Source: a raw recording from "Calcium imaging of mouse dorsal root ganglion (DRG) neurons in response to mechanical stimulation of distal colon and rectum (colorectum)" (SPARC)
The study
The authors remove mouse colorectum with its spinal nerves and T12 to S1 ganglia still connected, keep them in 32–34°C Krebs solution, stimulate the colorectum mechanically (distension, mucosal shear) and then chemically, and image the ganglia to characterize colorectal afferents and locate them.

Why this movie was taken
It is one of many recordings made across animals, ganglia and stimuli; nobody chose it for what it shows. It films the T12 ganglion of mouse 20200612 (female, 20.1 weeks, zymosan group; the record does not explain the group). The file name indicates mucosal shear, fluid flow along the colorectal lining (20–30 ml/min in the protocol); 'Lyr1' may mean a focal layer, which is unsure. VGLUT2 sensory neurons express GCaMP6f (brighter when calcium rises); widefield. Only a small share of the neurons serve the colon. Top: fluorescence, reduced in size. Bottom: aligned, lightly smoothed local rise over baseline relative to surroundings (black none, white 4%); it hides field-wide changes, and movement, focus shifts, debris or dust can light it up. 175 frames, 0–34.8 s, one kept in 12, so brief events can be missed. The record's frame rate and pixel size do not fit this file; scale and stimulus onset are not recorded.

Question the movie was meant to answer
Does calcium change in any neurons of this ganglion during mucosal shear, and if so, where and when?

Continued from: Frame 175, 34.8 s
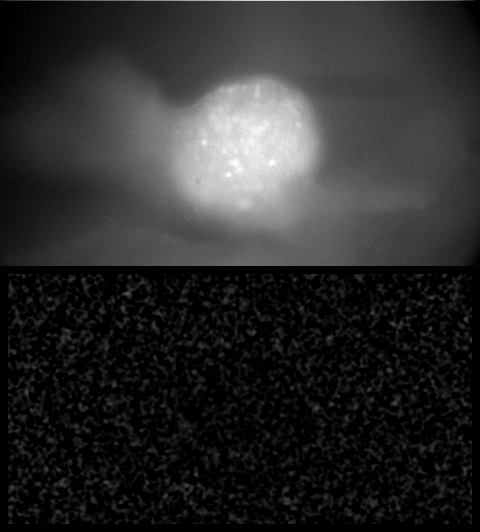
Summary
The T12 ganglion houses sensory neuron somata whose axons join peripheral targets to the spinal cord. Spikes reaching a soma open voltage-gated calcium channels, and GCaMP6f brightens until pumps and stores clear the calcium. Most of these neurons showed no detectable change over 34.8 s.

One neuron, right of the midline in the upper half, was probably already rising at the start, reached about 2% over baseline at 0.6–0.8 s and was back near the grain by 2.2 s. It rose again from about 31.0 s, peaked near 3.4% at 32.2 s, and kept a level tail near 1% to 34.6 s. Climbs and plateaus this long suggest repeated spikes, so these were probably two bursts. A second neuron, at the right margin, probably fired one burst, clear by 17.8 s, strongest at 18.6 s (about 1.2%) and nearly cleared by 19.8 s, with weak rises at 33.4–33.8 and 34.6 s. A blurred spot near the lower edge (16.6–17.2 s) is probably a deeper neuron, because recordings focused on another layer show a clearly active soma there. Patches low in the left half (17, 19.4, 21.2 s), near the left side (0.4, 7.0, 8.2 s) and inside the left margin (14, 21.8, 23.2 s) remain doubtful. The flickering lower-left point and the streaks beside the ganglion fit movement better.

The ganglion's own movement probably reveals the stimulus. It was still until about 4 s, was nudged at 4.2–6.2 s, trembled about twice a second at this sampling until about 27.6 s, and was then still again. The other shear recording of this ganglion shows a similar sequence, and in a distension recording the ganglion shifts in four steps of about 5 s.

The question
The movie answers partly. Calcium very likely changed in one neuron, right of the midline in the upper half (0–2.4 s and 31.0–34.6 s), very probably in another at the right margin (17.6–19.8 s), and probably in a deeper one near the lower edge (about 17 s). The best evidence is at 0.6–0.8, 18.2–18.8 and 32.0–33.0 s. If the tremor marks flow, the first neuron fired before and after shear and not during it, and the second fired more than ten seconds after onset. Both also fire in distension recordings, at times that differ between recordings. A link to shear is therefore not shown and looks unlikely for the first neuron. The onset is inferred, not recorded, and neither neuron is identified as colorectal. Sparse spikes, deep neurons and events between kept frames could all be missed. In other work mucosal afferents are rare in the splanchnic nerves, about 4% of their mechanosensitive fibres [PMC6288476], so few responses would be expected at T12.

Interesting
1. One neuron fired twice, about 31 s apart, while its neighbours stayed quiet. In one distension recording it also fired near 1 s and near 31.5 s, and in two other recordings it fired once, which a cycle of about 30 s would allow. It may be a slow intrinsic burster, perhaps sensitized in the zymosan group, or follow a slow rhythm of the gut wall. I am confident of the recurrence, less of the rhythm, and not of its cause. Recordings of several minutes without flow, and cutting or blocking the nerve between colorectum and ganglion, would separate these.

2. The second burst ended with a fast fall and then a level tail of almost a second, well above noise. A few late spikes could explain this, as could mitochondria releasing stored calcium on top of the usual 1–2 s recovery [PMC6513768]. The tail is secure, its cause is not. Full-rate imaging with intracellular recording, then blocking mitochondrial uptake, would test it.

3. The brightest resting somata never rose detectably. They may express more GCaMP6f, lie shallower, or have high resting calcium or damage that masks responses. The lack of response is moderately secure; the reason is not. Electrical stimulation of the nerve, a viability dye and a ratiometric calcium indicator would help.

